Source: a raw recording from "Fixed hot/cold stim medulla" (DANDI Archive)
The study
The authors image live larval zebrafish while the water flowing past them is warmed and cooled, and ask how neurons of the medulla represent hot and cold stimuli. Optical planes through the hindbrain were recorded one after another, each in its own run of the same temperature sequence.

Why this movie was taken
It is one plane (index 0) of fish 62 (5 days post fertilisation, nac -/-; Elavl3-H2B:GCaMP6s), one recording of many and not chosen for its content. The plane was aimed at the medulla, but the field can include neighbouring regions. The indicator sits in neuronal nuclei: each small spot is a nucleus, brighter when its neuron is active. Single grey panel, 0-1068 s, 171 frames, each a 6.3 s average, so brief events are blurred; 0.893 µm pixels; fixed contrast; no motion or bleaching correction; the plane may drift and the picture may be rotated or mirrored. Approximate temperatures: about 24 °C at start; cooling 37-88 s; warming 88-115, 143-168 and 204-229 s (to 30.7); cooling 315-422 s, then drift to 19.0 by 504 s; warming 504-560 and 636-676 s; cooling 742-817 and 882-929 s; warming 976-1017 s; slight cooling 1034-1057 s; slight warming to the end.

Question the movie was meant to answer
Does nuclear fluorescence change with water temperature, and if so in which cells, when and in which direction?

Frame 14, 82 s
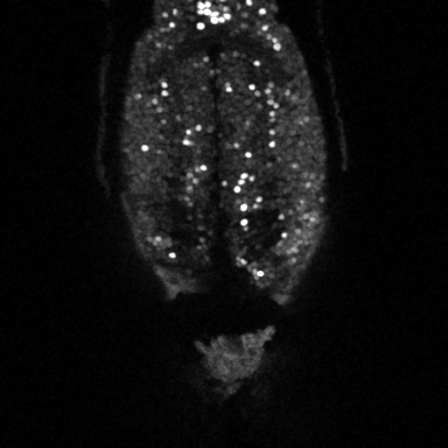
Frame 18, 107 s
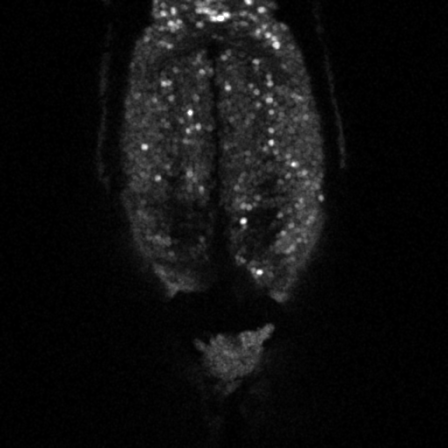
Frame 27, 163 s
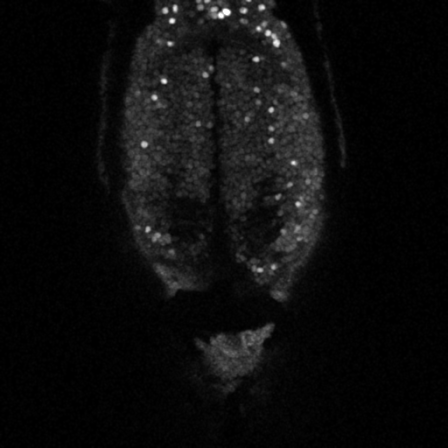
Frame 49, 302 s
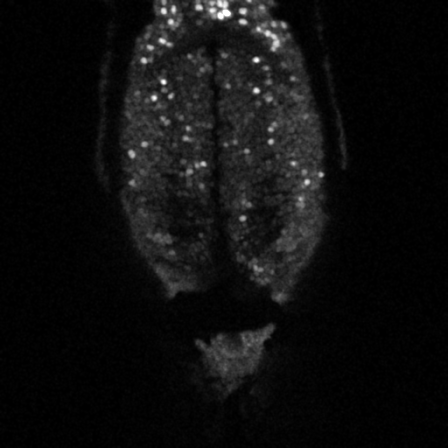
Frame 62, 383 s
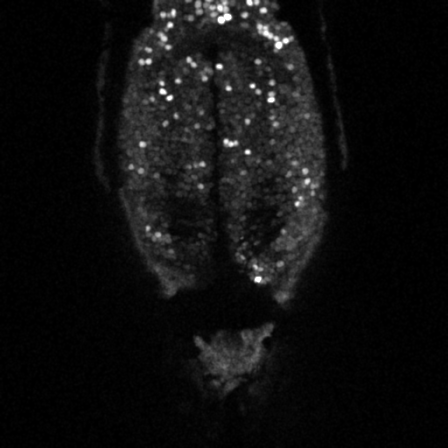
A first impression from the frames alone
Switch-like cold-level row that turns off soon after rewarming starts, while the water is still cold. Seen: the same neurons are bright at the cold end of all three deep coolings (82-88, 402-484, 911-980 s). They are nearly silent throughout the cooling from 30 to 24 °C (773-880 s). They switch on within about 12 s near 22-23 °C, stay on for up to about 100 s, and by 515 s are nearly off although warming began at 504 s and the water is only about 20 °C. They are off again by 1005 s. Known: GCaMP6s in nuclei is slow, so a loss within one or two frames means firing stopped at or before the visible fall. Inference: the row combines a cold threshold with a veto by rising temperature (warming-evoked inhibition, or loss of a cold drive that needs non-rising temperature). Pure level coding would switch off at or above the switch-on temperature, allowing for lag. The sag during the long hold leaves adaptation as a rival for the 515 s loss.

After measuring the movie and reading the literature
Cold-activated neurons quit earlier after longer cold
In one plane of one zebrafish larva, a short row of cold-activated hindbrain neurons went quiet within about 10-20 seconds of rewarming, at 20-21 °C, after two long cold spells (8 of 8 cells), but after one short cold spell most stayed on until about 22.7 °C, so rising temperature alone does not explain the switch-off.

The proposed veto by warming fails its first available test. In the first rewarming of this recording the row of cold-activated nuclei did not switch off early: only 2 of 8 cells at 21 °C, and 1 of 8 at 22 °C, were dimmer on rewarming than on cooling. Half-fall came at 22.7 °C, at or above the switch-on temperature.

The rest of the observation holds. Beside the midline, roughly ten nuclei are bright at each cold extreme and nearly silent at 30 °C and during cooling to 24 °C. After both longer cold periods, 8 of 8 measured cells are dimmer on rewarming than on cooling at the same temperature, with half-fall at 20.0 and 21.1 °C. Simple deconvolution leaves these gaps in 8 of 8 cells and mostly leaves none in the first episode. Averaging, clipping, drift and bleaching do not account for this.

What differs between episodes is time spent cold. Fourteen seconds into warming, 6 of 7 cells kept more signal after the short cold than after either long one, although the first and second warming rates were similar. All 8 cells sagged before warming began, one by more than half. Adaptation to maintained cold explains this most simply, and a model of it beats level, rate and veto models in 8 of 8 cells by BIC. That is inference. The fall does steepen at rewarming, so sensitivity to warming may add to it. With the first episode held out, static level predicts best; with the third held out, the veto model is slightly ahead. The short cold was also the first, so order and duration cannot be separated.

The claim covers this row only. Its nuclei were not matched to other planes. Other cold cells in this fish share the hysteresis after the long hold (20/24, 70/79 and 60/69 cells), but fish 85 does so weakly (24/40) and fish 94 does not at 21 °C (68/147). The history effect does not repeat in them (9/20, 30/58, 23/50, 7/20, 37/121). Field-wide events, perhaps movement, coincide with small bumps in the row but not its plateau; no tail record exists.

The source paper was not found. The nearest paper opened describes mouse lamina I neurons with thresholds mostly of 22-27 °C that adapt in stable cold; cold-excited hindbrain neurons in larval zebrafish are also described. What remains new is the duration-linked switch-off temperature in one fish. Equal small warming steps after holds of different length, in shuffled order, would settle it.

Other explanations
1. Warming-evoked inhibition alone, about 15%. For: fall steepens at 504 and 976 s; best held-out episode 3 (0.958). Against: episode 1 warming at a similar rate left a median 1.13 of the signal at 14 s; sag before warming in 8/8; BIC worse in 8/8 cells; held-out episode 1 0.203.
2. Level plus rate of change, about 13%. For: R2 0.930; within 10 BIC units of adaptation in 2 of 8 cells. Against: BIC worse in 8/8; coefficient at its bound; rate+adaptation has the best in-sample R2 (0.964) but fails held out (0.28-0.48).
3. Thermometer lag or timing error, about 8%. It gives hysteresis of this sign. Against: free lag reaches R2 0.879 only, and 4-5 of 24 other cold cells in the plane show no such gap in episode 2 while the rest fall later (median 21.0 against 11.0 s). For: most cold cells in the plane do share the hysteresis in episode 2 (20/24).
4. Movement, arousal or habituation across the session, about 7%. For: global events at 38-43, 370 and 521 s coincide with row bumps, r = 0.47 in warm frames. Against: r = 0.08 overall, -0.15 in the cold. No tail record.
5. Drift, bleaching or clipping, about 2%: structure stable, episode 3 recovers, less clipped cells agree 5/5.

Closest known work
Nearest: PMC8374708 (opened at passages), mouse lamina I projection neurons. Same: cold thresholds mostly 22-27 °C, set by end temperature, and responses decline in stable cold. Differs: mouse spinal cord, faster ramps, adaptation within seconds. Left as new: a fish hindbrain row in which switch-off temperature on slow rewarming differs between long and short cold.
PMC10310322 (opened): larval zebrafish; a cluster excited by colder temperatures, mainly hindbrain and midbrain. Differs: 10 s history; passages read do not describe long holds or branch-dependent switch-off.
PMC4843090 (opened at passages): insect cold receptors excited by cooling, inhibited by warming; the form of rival 1, in another animal and at the periphery.
PMC12151342 (opened at passages): zebrafish temperature and motor integration; nothing on cold adaptation in passages seen.
PMC10624821 (not opened, abstract): fly ON transients.
PMC5985529 could not be read; PMC10849089 returned a different article.

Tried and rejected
- Half-of-peak off-latency is biased by the sag; replaced by half of the pre-warming level, which weakened the episode 1 versus 2 latency contrast to 62% of cells.
- Generalising history dependence to cold cells as a class: rejected, 9/20, 30/58, 23/50, 7/20, 37/121. Episode 1 versus 3 is higher in three movies (53/58, 40/50, 113/121; also 14/20 and 11/20), but episode 3 warms faster there or in parts.
- Hysteresis in all fish: rejected. Fish 94 reverses at 21 °C in episode 2 (68/147) and episode 3 (24/147); fish 85 reverses in episode 3 (14/40).
- No model predicts all three held-out episodes best.
- Processing: averaging over 6.3 s can shift a crossing by only a few seconds, while the episode 2 gap of 2.4-3 °C corresponds to roughly 25-30 s. Smoothing of 0.8 px could mix adjacent nuclei, so cell counts are approximate. Clipping was tested with the 5 least clipped cells. The movie is the whole recording, so excerpting is not an issue; a single plane cannot show the rest of the group.

